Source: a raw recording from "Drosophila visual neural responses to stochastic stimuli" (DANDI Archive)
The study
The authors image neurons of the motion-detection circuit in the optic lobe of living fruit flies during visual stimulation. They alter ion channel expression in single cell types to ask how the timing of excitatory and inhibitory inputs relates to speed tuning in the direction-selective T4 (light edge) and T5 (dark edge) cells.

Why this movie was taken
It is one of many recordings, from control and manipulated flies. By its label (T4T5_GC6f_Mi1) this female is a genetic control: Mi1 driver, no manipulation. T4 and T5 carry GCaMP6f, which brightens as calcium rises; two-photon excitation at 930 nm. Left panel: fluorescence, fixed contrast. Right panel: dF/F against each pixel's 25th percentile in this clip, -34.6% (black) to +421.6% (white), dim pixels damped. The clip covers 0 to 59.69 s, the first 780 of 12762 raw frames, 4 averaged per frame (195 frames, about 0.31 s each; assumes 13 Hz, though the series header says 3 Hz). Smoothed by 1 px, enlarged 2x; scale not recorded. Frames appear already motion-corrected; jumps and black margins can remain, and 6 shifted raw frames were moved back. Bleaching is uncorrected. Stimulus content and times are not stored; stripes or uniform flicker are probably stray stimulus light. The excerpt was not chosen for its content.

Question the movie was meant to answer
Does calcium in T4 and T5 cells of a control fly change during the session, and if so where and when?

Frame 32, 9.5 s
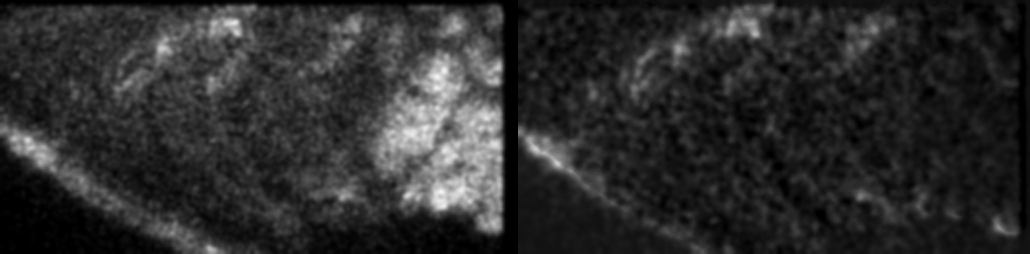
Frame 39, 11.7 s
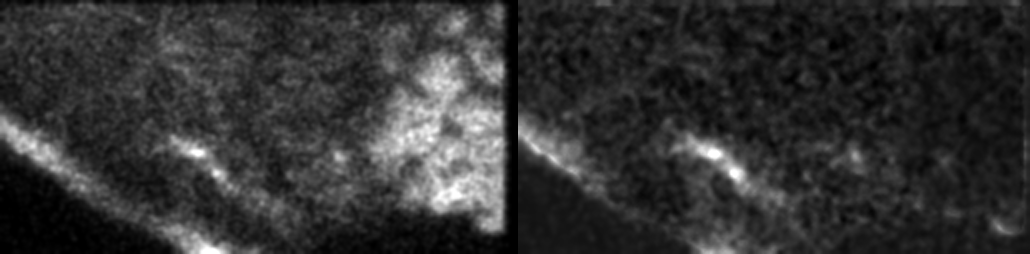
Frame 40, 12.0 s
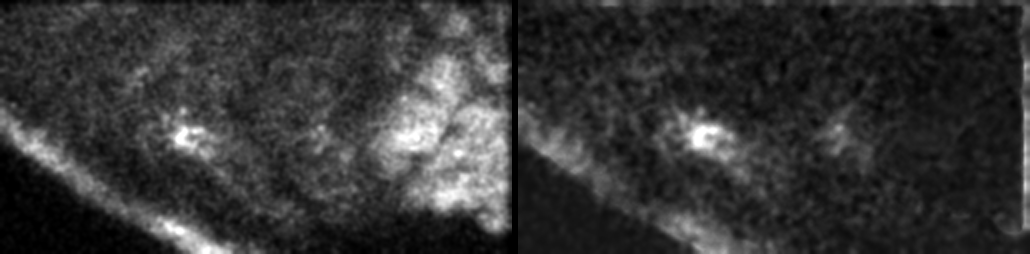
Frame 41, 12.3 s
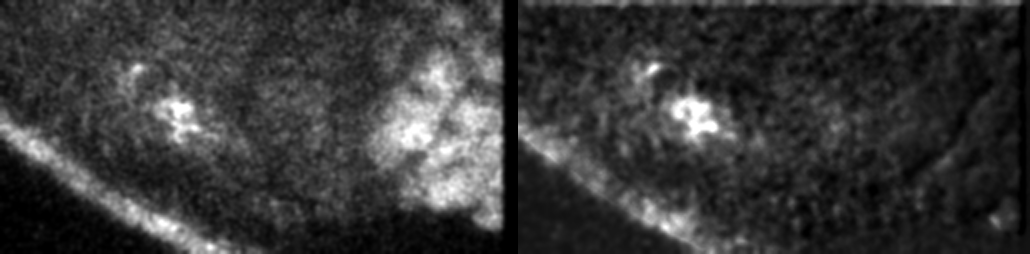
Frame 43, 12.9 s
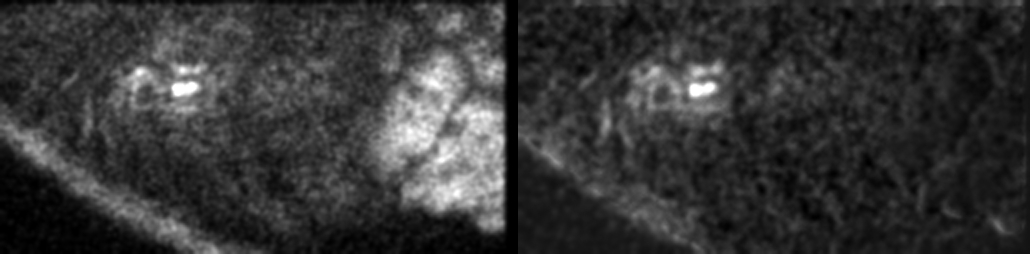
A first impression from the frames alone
Each outward sweep has a precursor at the opposite end of the neuropil, for both polarities. Before the strip lights up at the gap, processes at the far side of the neuropil fire: the arc at 8.3-10.2 s, a cluster at 20.9-22.2 s, and the arc again at 56.6-57.8 s. The brightest part of each lies at nearly the same site. The strip follows about two seconds later and starts elsewhere. The precursor occurs in a dark bout with a silent band as well as in bright bouts, so it is not only an ON flash response. A similar faint arc opens bout three, where the terminal direction is reversed, so the arc may depend more on time since onset than on sweep direction. A single edge crossing a single map does not explain this two-part response. I infer a second layer or a second part of the visual field, perhaps with another preferred direction, or a stimulus with more than one moving component.

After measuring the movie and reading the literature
An early arc precedes each outward sweep
In one fly, a patch of motion-sensing cells lit up about two seconds before a travelling strip in all three bouts of one direction; the strip reverses in opposite bouts, but the arc itself does not clearly follow, so why it comes first is unsettled.

What could not be shown comes first. I expected the arc to be simply an earlier point on the path of one moving edge. That requires arc pixels to fire late when the sweep runs the other way. They mostly do not: reversed order wins in 6 of 16 early tiles for light edges and 0 of 4 for dark. Why the arc leads is therefore unsettled, and the claim is limited to one fly.

T4 and T5 report moving light and dark edges, with terminals arranged by preferred direction and by position in the visual field (established; PMC7069908, PMC8769539). In 3 of 3 outward bouts the top of the arc rises 2.31, 1.95 and 1.87 s before the strip base, at 11-17 baseline SD. The brightest point keeps its place. The two light-edge bouts match closely (r=0.89), the single dark bout less (0.57 and 0.41). It is not only an arc: ten of 23 early tiles lie in or under the band at lower left, probably medulla T4 dendrites by position (inferred).

The strip does reverse. In bouts 3 and 4 it runs the other way; reversed order wins in 48 of 63 main-sweep tiles for light and 23 of 32 for dark edges. The upper region behaves as two groups in bout 3. Six early tiles on its right fire only after the strip, at 6-19 SD, which the first reader missed. The arc proper and band, among 14 tiles, fire only early; arc tiles are weak there, band tiles strong. The 'faint arc' of bout 3 is thus there, but its pattern differs from the bout-1 arc (r=0.27).

Stray light gives one near-monotonic ramp per bout in 3 of 5 movies, with pauses, so one edge per bout is likely but more components are not excluded. In other flies, early pixels recur in bout 5 in 3 of 4, but no dark-bout precursor is seen in any of 4. The light and dark generality in the title holds for this fly only.

My preferred account, about 0.5, is one edge reaching two patches of visual field, or two layers, in turn. The first reader's 'second layer or part of the visual field' stays plausible, and dependence of the arc on time since onset is not excluded. Averaging cannot create a two-second delay, but a single slice through a folded map could create the look of opposite ends. Edge directions are not logged and the source paper could not be opened. This is a modest example of known retinotopy and direction selectivity.

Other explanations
1. Arc timing tied to bout onset or to local luminance change (first reader's suggestion): NOT excluded for the arc proper and band, which are early in bout 3 too (14 of 23 early only). Against: the arc is weak in bout 3 (4-7 SD v 8-15), 6 upper sites are late only, and the whole arc differs in pattern. About 0.2.
2. Two or more moving components: fits the two phases, the double peak of the left band and the stray-light pauses. Against: one overall ramp per bout in 3 of 5 movies, which does not exclude it. About 0.15.
3. Another layer or preferred direction in the same visual patch: compatible with everything measured. About 0.1 alone, more as a contributor.
4. ON flash: against, precursor also in the one dark bout. <0.05. Artefact: <0.03.

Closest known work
Nearest: PMC8769539 (opened at passages). GCaMP6f in T4/T5 terminals, ON and OFF edges crossing the full screen, retinotopic tuning maps within subtypes. Same: cells, indicator, edge stimulus type (inferred here), position-ordered direction-selective responses. Differs: no arc-then-strip sequence in the passages read. Left as new: only a description of this sequence in one plane of one fly, cause unknown.
PMC12488493 (passages): preferred direction of T4 varies over the visual field; anatomy and electrophysiology. PMC5047565 (passages): patches of terminals for cardinal and diagonal gratings; no edge timing. PMC7069908 (passages): T4 light edges, T5 dark edges, four layers; background.

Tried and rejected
Measurements against my reading: early tiles do not follow the reversal; bout-1 arc and strip pixel masks gave nothing at the mirrored time in bouts 3 and 4 (arc z=-0.3, 0.9; strip 0.1, 0.5); arc top pixels in bout 3 peak early at 5-6 SD and not late; late bout-3 pattern does not resemble the bout-1 arc (r=0.10); other5 whole-plane light: reversed 0.02, forward 0.30; dark precursor absent in 4 of 4 other flies. Stray light: main movie and other5 backstep 0.07-0.78, so they are not usable logs; calcium contaminates them. The shuffle null in a check tests tile identity, not the arc. Medulla-band kymograph shows no clean direction. Lags were free within 1.5 s, and differ between flies.
Data handling: 4-frame averaging limits timing to 0.31 s and cannot make a 2 s delay. One plane is excerpted, so apparent 'opposite ends' may be a slice through a folded map. 8-bit display data and local registration limit weak signals, and the 60 s excerpt gives 3 outward and 2 reverse bouts, with bout 5 cut. The 13 Hz rate is unverified and scales all times.

